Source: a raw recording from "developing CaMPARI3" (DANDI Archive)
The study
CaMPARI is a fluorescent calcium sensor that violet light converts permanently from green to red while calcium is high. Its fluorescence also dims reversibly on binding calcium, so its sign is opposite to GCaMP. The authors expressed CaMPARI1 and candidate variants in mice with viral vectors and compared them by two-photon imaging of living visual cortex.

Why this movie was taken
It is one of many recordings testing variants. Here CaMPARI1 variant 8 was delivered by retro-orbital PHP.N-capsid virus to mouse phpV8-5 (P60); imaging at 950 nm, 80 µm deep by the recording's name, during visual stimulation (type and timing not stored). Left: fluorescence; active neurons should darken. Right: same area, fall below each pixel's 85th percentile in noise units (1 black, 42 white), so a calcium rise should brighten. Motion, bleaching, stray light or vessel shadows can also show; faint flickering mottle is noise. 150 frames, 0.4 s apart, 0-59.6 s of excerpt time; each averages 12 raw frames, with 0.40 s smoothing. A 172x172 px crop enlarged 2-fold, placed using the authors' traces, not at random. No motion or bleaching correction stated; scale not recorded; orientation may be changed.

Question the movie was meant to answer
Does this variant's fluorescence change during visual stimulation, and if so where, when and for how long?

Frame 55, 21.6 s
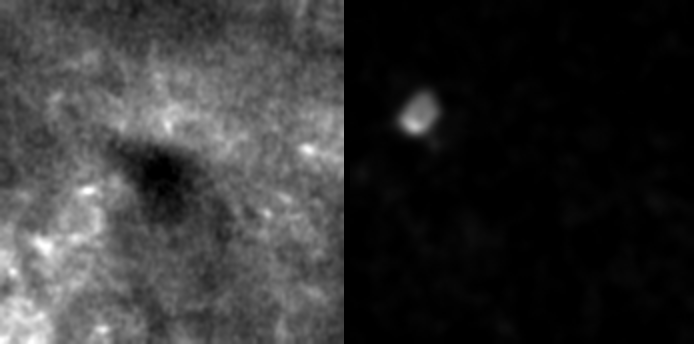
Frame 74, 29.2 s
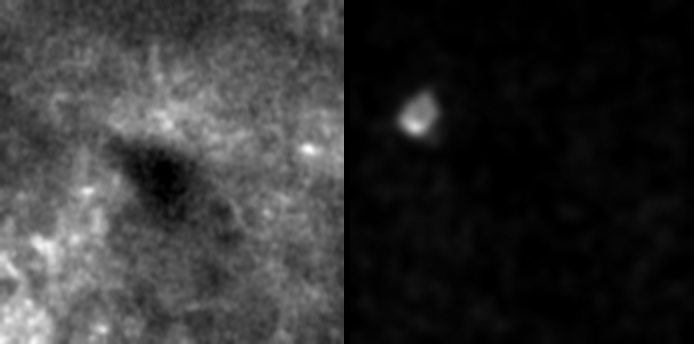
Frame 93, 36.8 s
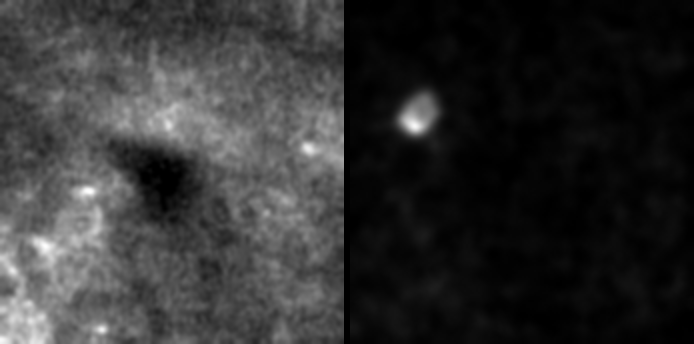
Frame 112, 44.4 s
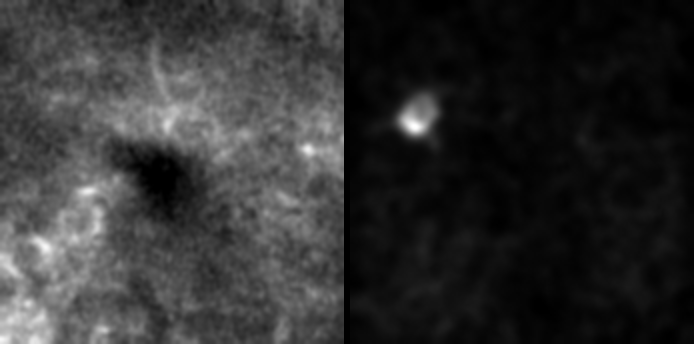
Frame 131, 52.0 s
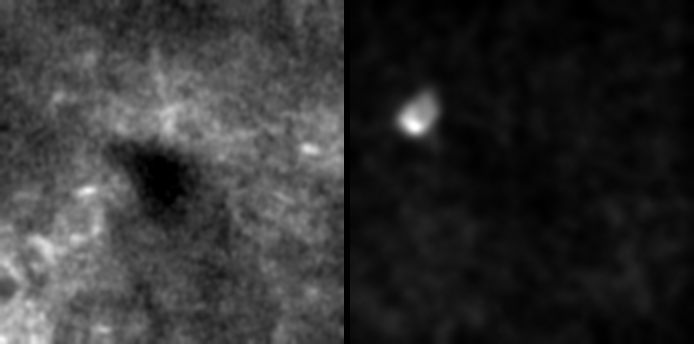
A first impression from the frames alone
One cell loses all its visible sensor light in about 4 s and does not recover in the remaining 37 s. Seen: the cytoplasmic ring is bright until about 18.4 s, faint at 20.4 s, absent by about 22.4 s, and still absent at 59.6 s, while nearby puncta and the possible second soma persist. Known: calcium dims CaMPARI reversibly, and the notes cite a release time near 3.4 s for purified CaMPARI1, so a finished spike train should have started to reverse. Inference: either calcium stays high enough to keep the sensor nearly saturated (sustained firing, calcium overload, failed extrusion), or the cell has lost functional sensor. An alternative the notes do not name is membrane permeabilisation, for example by light damage: soluble sensor could leak out over seconds and leave the same lasting, cell-shaped loss.

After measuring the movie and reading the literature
A neuron goes dark within seconds and stays dark
In a living mouse's visual cortex, one neuron labelled with a calcium sensor that dims when calcium rises faded to the level of its surroundings in about 4 seconds and stayed dark for the last 36 seconds of the clip; a neuron in another clip from the same mouse did likewise, and the cause, perhaps calcium overload or a leaking cell, was not tested.

One neuron, seen as a bright ring of cytoplasm around a darker nucleus, glows for 18 s and then fades to the level of the surrounding tissue within about 4 s. Its signal above local background falls from 116 units to 2 and is -1 in the last 6 s; after frame 66 it never exceeds 12% of its earlier value. An attached neurite fades too, and the outline neither moves nor swells. It is the only one of 8 bright objects in the field to do so; the other 7 keep at least 82% of their local contrast. The fading is real and belongs essentially to this cell. The field also fades slowly, a little faster at 18-24 s, and tissue just outside the cell drops about 2% with it.

What cannot be tested here comes first: whether the cell recovers later, whether it is still intact, whether calcium is high, and whether the laser is to blame. The excerpt was chosen for its dip and ends 36 s after the fall. Averaging and smoothing could soften the onset but not create the step.

This sensor dims when calcium rises. Dips in two movies from other mice, one with the same variant, reverse with a half-width near 2.4 s, and purified CaMPARI1 releases calcium in about 3.4 s. A finished spike burst therefore does not fit. Either calcium stays high or working sensor is gone. Saturated CaMPARI1 should keep about a seventh of its light. No such residue was found (0.009 and -0.03 where about 0.17 was expected), and a test injection was recovered, but chance places reach that value 2-3% of the time, variant 8's contrast is unknown and dark somata mask residues. That is a weak lean towards sensor loss, no more.

An abrupt, lasting loss repeats in 1 of 5 other movies, the one from the same mouse; a second spot there fades gradually, and patches of tissue dim by a quarter to a third. In the 4 movies from other mice it occurs in 0 of 28 objects. So it is known in one animal only, with depth and power unmatched.

An injury-type event is my best guess (about 0.65), ahead of a long physiological plateau (0.15) and chromophore quenching (0.10). No source paper was found. The nearest known result is sustained calcium overload in dying cortical neurons in vivo (PMC5501159), so only the seconds-long onset in an inverse sensor would be new. The practical value is a caution: the clearest dip in a recording may be a failing cell.

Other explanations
1. Long physiological calcium plateau in a viable cell, about 0.15. For: cell-specific reversible dimming is what the sensor does, and 36 s is a short watch. Against: complete and flat, unlike the two measured dips of 2.4 s. Later raw frames (5194-9640) would decide; not available here.
2. Quenching or photoswitching of the chromophore, or acidification, in a dying or living cell, about 0.10. Not separable with one green channel.
3. Photobleaching, about 0.04. For: slow field-wide fade, and cell signal drifts down slightly before the event. Against: abrupt onset in 1 object of 8.
4. Focus or z movement, about 0.04. Against: 7 of 8 objects keep 0.82-1.05 of their contrast, no lateral shift. Displacement of one cell alone is not strictly excluded.
5. File, scaling, averaging or excerpt artefact, about 0.02. Averaging 12 frames and 0.4 s smoothing can soften the onset but cannot create a step lasting 37 s at one place. The excerpt does matter: it was chosen for the clearest dip, and its end hides any later recovery.
6. Spreading depolarisation or seizure as driver: conceivable for the patchy fall in the second movie. In the main movie the field fall is nearly uniform (late = 0.82 x early + 30, r 0.99), with only the small extra slope at 18-24 s in its favour.

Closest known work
Nearest biology: PMC5501159 (passages opened). Sustained calcium overload in single neurons in living mouse cortex during induced apoptosis, and mention that thermal ablation spills cell contents. Same: lasting single-neuron calcium rise in vivo. Differs: deliberate dye bleaching, overload 2-3 h later, GCaMP6s. Left as new: only an inverse-sensor example with a seconds-long onset caught without deliberate injury, and only if calcium or leakage is the cause.
Nearest method: PMC9871923 (passages opened). CaMPARI1 and 2, 950 nm, 30 Hz, mouse V1; stimulus-locked dimming in some neurons; no permanent loss in passages read.
PMC6202339 (passages opened): CaMPARI1 dF/F 5.9 and k_off 0.29 per s in vitro.
PMC11232372 (passages opened): calcium-filled, unresponsive neurons with damage; neonatal slices, onset not shown.
PMC4857403 (passages opened): sustained neuronal calcium rises and spreading depolarisations after stroke, over hours.
PMC10570384 (passages opened): CaMPARI2 snapshots; no such event in passages read.

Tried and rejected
- Motion and lateral drift: registration, correlation, centroid and radius stable.
- Field-wide step at 18-22 s: no step, but a slightly steeper fade.
- Order of fading: quadrants differ by about 0.5 s, no robust wave; the seemingly earlier spot and neurite are too noisy to order.
- Swelling or leaking halo: not seen.
- Residual ring as a test of saturation: none found, positive control recovered, but too weak to decide.
- Exponential against linear kinetics: not separable in the main movie (rms 0.040 and 0.037); linear better in the second.
- Searches for permanent dimming or laser-induced calcium rise: no direct match.
- Could not run: later raw frames, matched-power comparison, viability or second-colour checks.

